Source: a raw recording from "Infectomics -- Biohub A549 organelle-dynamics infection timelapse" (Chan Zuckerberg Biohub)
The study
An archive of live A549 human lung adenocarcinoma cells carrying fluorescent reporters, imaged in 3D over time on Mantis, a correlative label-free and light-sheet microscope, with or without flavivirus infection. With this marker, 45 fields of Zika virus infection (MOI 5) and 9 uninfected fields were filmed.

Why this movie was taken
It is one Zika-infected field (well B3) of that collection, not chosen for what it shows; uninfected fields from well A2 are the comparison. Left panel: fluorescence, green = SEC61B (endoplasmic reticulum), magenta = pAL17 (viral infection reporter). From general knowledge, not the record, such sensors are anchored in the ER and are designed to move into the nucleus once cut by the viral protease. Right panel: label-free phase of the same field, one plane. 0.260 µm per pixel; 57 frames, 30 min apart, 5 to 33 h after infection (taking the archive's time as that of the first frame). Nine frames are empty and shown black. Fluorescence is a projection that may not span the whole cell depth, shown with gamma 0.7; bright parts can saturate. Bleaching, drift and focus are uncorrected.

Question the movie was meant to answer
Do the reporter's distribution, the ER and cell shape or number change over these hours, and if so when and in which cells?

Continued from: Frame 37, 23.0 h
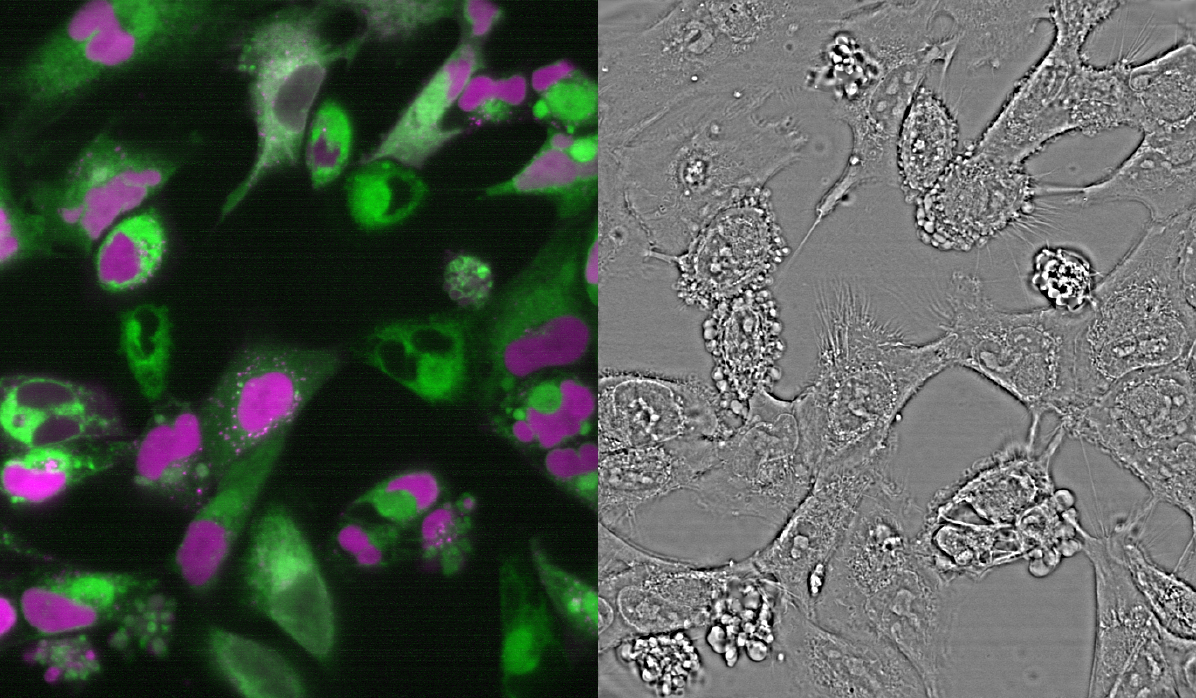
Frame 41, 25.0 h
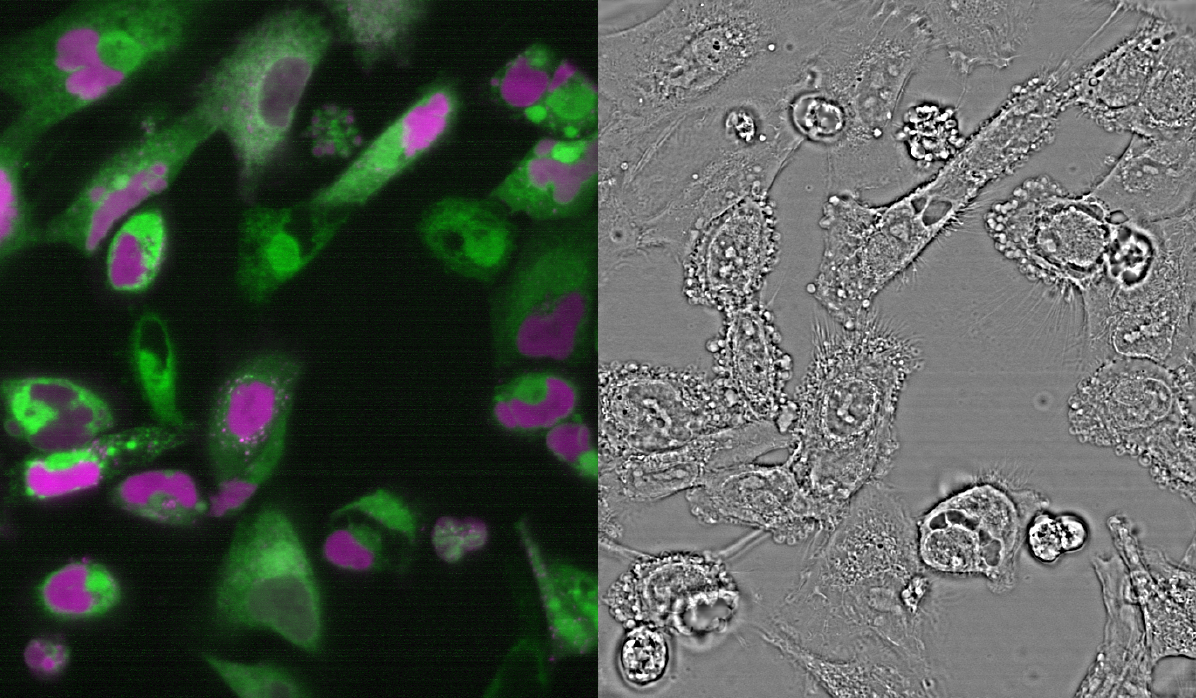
Death continues while survivors retract, enlarging the open gap. The compact SEC61B-rich cell beside the pale daughter is intact at 23.5 h but a cluster of reporter-containing fragments by 24 h, an apoptosis-like collapse. The lower central blebber becomes a detached corpse; above it, a bright pAL17 nucleus disappears between 24 and 24.5 h while SEC61B remains, suggesting nuclear leakage or departure of an overlapping cell.

Contraction again proves reversible in the SEC61B-rich mesh cell, which respreads. Another SEC61B-rich, reporter-poor cell pulls away from the loaded cell. The dark lobes around its rounded ER mass contain nucleoli in phase, so they are probably one folded nucleus rather than vacuoles. After the tether between the two is lost, the loaded cell shortens, with its nucleus still bright.

ER change is now clearer in several cells: compact, rounded SEC61B masses sit against indented nuclei, newly distinct at far upper left. This fits Zika remodelling, though centrosomal ER remains possible.

The elongated upper cell's nucleus brightens strongly between 24 and 25 h, but it is a daughter of the 22.5 h division, so reimport and nuclear compaction explain at least part of the gain and it is a poor test of new cleavage. The pale daughter stays dim.

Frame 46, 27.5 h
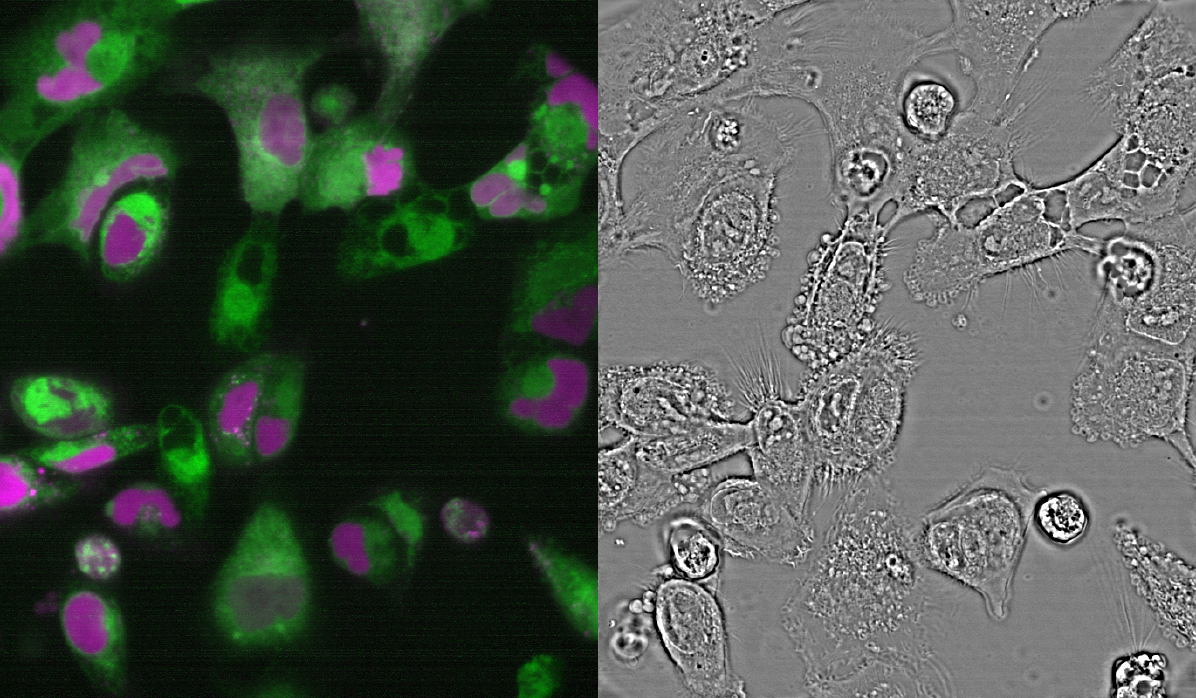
The pale daughter at the top now probably shows a late response to viral protease. Its nucleus, dim since its division at about 16.5 h, gains pAL17 gradually from about 25.5 h and holds roughly three times its diffuse cytoplasm by 27.5 h, with no new division. The large lower cell does the same on a fainter scale: it expresses little reporter, and its nucleus, darker than its cytoplasm until 23 h, now clearly exceeds it. Two cells converting within hours of each other, long after most of the field, suggest late infection or slow build-up of protease. The elongated upper daughter lets go of its upper attachment and shortens by 27 h; its nucleus stays bright.

ER remodelling does not require a pAL17 response: several reporter-poor cells keep a rounded SEC61B mass beside a dark, probably nuclear, area. At upper right, SEC61B outlines multiple voids, favouring vacuoles, though clear spaces between cells coexist in phase.

The apparent second nucleus beside the loaded one belongs to an overlapping neighbour that slid upward, not to a division. At the lower-right edge a SEC61B-positive cell probably collapses by 27 h, while older corpses compact or drift.

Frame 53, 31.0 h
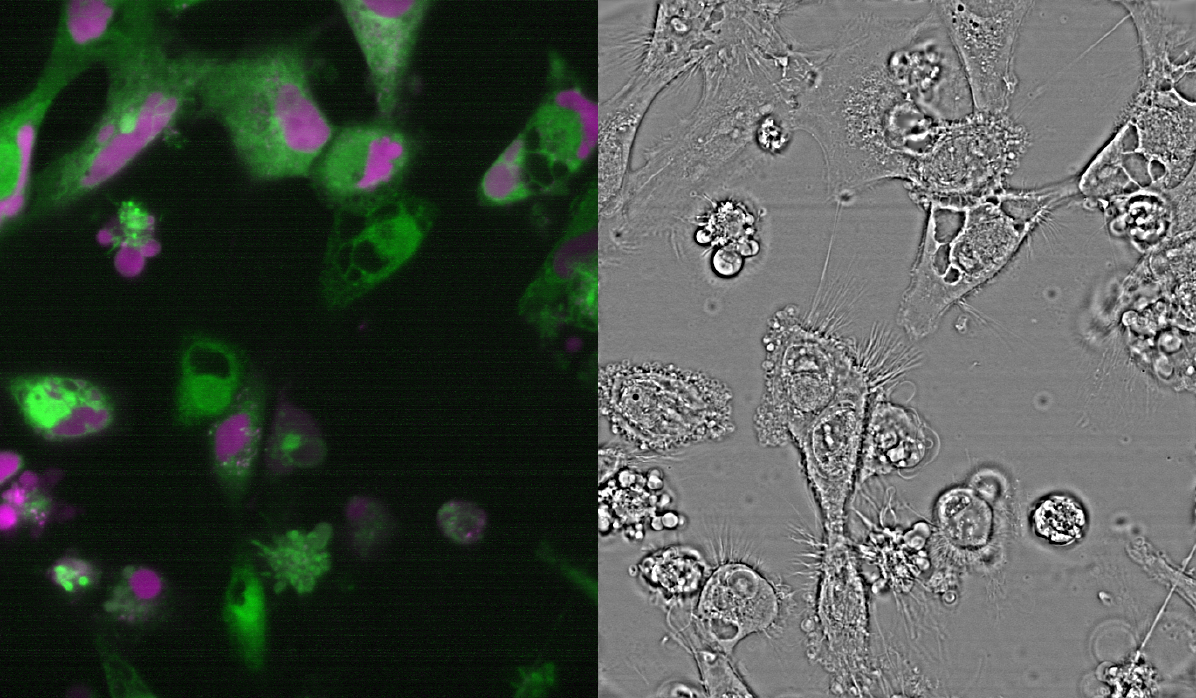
Death accelerates, with several cells failing between 29 and 31 h. The compact upper-left cell, with its large SEC61B mass and pAL17 nucleus, is intact at 29.5 h but blebbing by 30 h; SEC61B and pAL17 then segregate into different fragments, as in apoptosis. A brightly pAL17-positive cell at far left blebs violently in the same window, its reporter gathering in separate balls, and one at the right edge is blebbing by 31 h. The large lower cell also collapses by 30 h. Its nucleus was faint but had come to hold more than twice its cytoplasmic pAL17, so a late, weak reporter gain preceded this death too.

The punctate central cell's neighbour dies differently: its nuclear reporter fades by 29 h, leaving a faint, ballooned body around a SEC61B knot. This suggests leakage, perhaps lytic or secondary necrosis.

Survivors remain active. The reporter-poor cell with the rounded ER mass releases its upper tether and broadens, keeping that mass, so the remodelling is tolerated for hours. The formerly pale daughter keeps brightening in its nucleus, supporting late cleavage.

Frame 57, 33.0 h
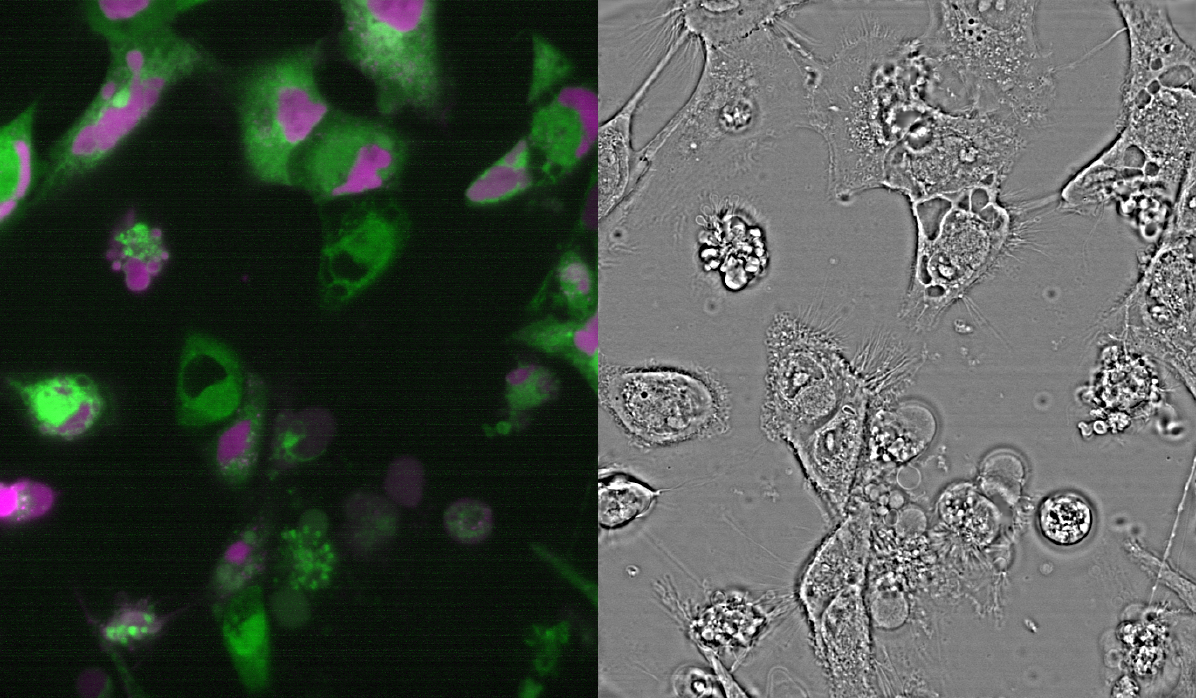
Death enters a late, swelling phase while many survivors keep an organised ER. The blebbing right-edge cell breaks into a compact cluster by 31.5 h. Around the ballooned neighbour and nearby lower corpses, smooth, pale blisters persist or enlarge, some holding faint pAL17; this fits secondary necrosis, as failing membranes admit water.

Blebbing again proves an unreliable sign of death. The far-left pAL17-bright cell loses its blebs in place between 31.5 and 32.5 h and becomes smooth and tapered, so it probably recovered, although replacement by a neighbour at the field edge cannot be excluded. The round lower-left cell spreads, migrates and joins the elongated SEC61B-rich cell, keeping its pAL17 nucleus.

The rounded ER masses probably deform nuclei: the reporter-poor cell's dark nuclear area becomes kidney-shaped around its mass, and the left cell's pAL17 nucleus narrows to a small crescent beside dense SEC61B. The upper survivors' nuclei stay pAL17-rich. Infection probably drives these changes: at the same age, two uninfected fields from well A2 are nearly confluent, with dim nuclei, reticular ER and only occasional corpses.

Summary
Zika replicates on the ER, where its protease should cut pAL17 and free a nuclear-entering fragment. From 5 to 8 h the A549 cells mainly migrated and reshaped, with reticular SEC61B. Nuclear pAL17 then rose in many cells, not only the heavily loaded one: several nuclei had brightened by 8.5 to 9.5 h, and by 14.5 h a typical reporter-filled nucleus was about twice as bright as at 5 h. In other work a similar reporter began to enter nuclei about 8 h after dengue infection (PMC9640912). Cells divided between about 11.5 and 17.5 h, and once more at 22.5 h; pAL17 dispersed at mitosis and usually refilled daughter nuclei within about an hour. SEC61B gathered into compact masses beside indented nuclei, first clear at 13 to 14.5 h and common by 21.5 h, probably through viral ER remodelling. Apoptosis-like breakup began at 18–18.5 h, spread from 20.5 h and accelerated at 29–31 h. Ballooned bodies joined the fragments by 33 h, when survivors bordered a much larger open gap. Contraction and blebbing sometimes reversed, so neither alone marked death.

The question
Yes, all three features change. pAL17 moves into nuclei unevenly: the loaded cell and several neighbours between 7.5 and 10.5 h, most reporter-expressing cells by 14.5 h, and the pale daughter and the faint large lower cell only from about 25 h (compare 5, 8.5, 14.5 and 27.5 h). SEC61B goes from mesh to juxtanuclear masses in many cells, including reporter-poor ones (14.5, 21.5, 33 h). Cells cover about 66% of the field at 20 h but 37% at 33 h, despite earlier divisions, although migration across field edges prevents an exact count (21.5, 31, 33 h). Two uninfected fields from well A2 do the opposite: their nuclei stay dim and fade, their ER stays reticular, and cells spread from 40–49% to 75–94% of the field; an infected field in well B2 shows the nuclear gain and deaths again. This supports Zika as the cause. The two control fields share one well, and bleaching, focus, overlap and expression differences limit single-cell timing.

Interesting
Rounded ER masses sit in nuclear indentations, and one reporter-poor cell kept its mass for hours. They could be viral replication compartments, like the perinuclear ER clusters described for Zika (PMC10754076), or displaced centrosomal ER. Lobed or kidney-shaped nuclei also occur in uninfected cells, but I saw no such rounded masses there. Staining for dsRNA, NS3 and pericentrin, plus electron microscopy, would separate these.

One large cell divided normally at 22.5 h, but two other mitosis-like cells did not clearly do so: beside it, an angular cell regained a single nucleus, later dumbbell-shaped, and the kidney-nucleus cell at far left stayed undivided behind an SEC61B ring. Infection might cause mitotic slippage, or I misread leakage or stress, or missed a sister. My confidence is low. A histone reporter and a tubulin marker would decide, compared with uninfected cells.

Dying cells took different forms: some split SEC61B and pAL17 into separate fragments, while another lost nuclear reporter and ballooned around an ER knot. This could mean apoptosis beside lytic death, or secondary necrosis at different stages. I am confident of the forms, moderately of the mechanisms. Caspase-3 reporters, a membrane-impermeant dye, and caspase or MLKL inhibitors would test it.

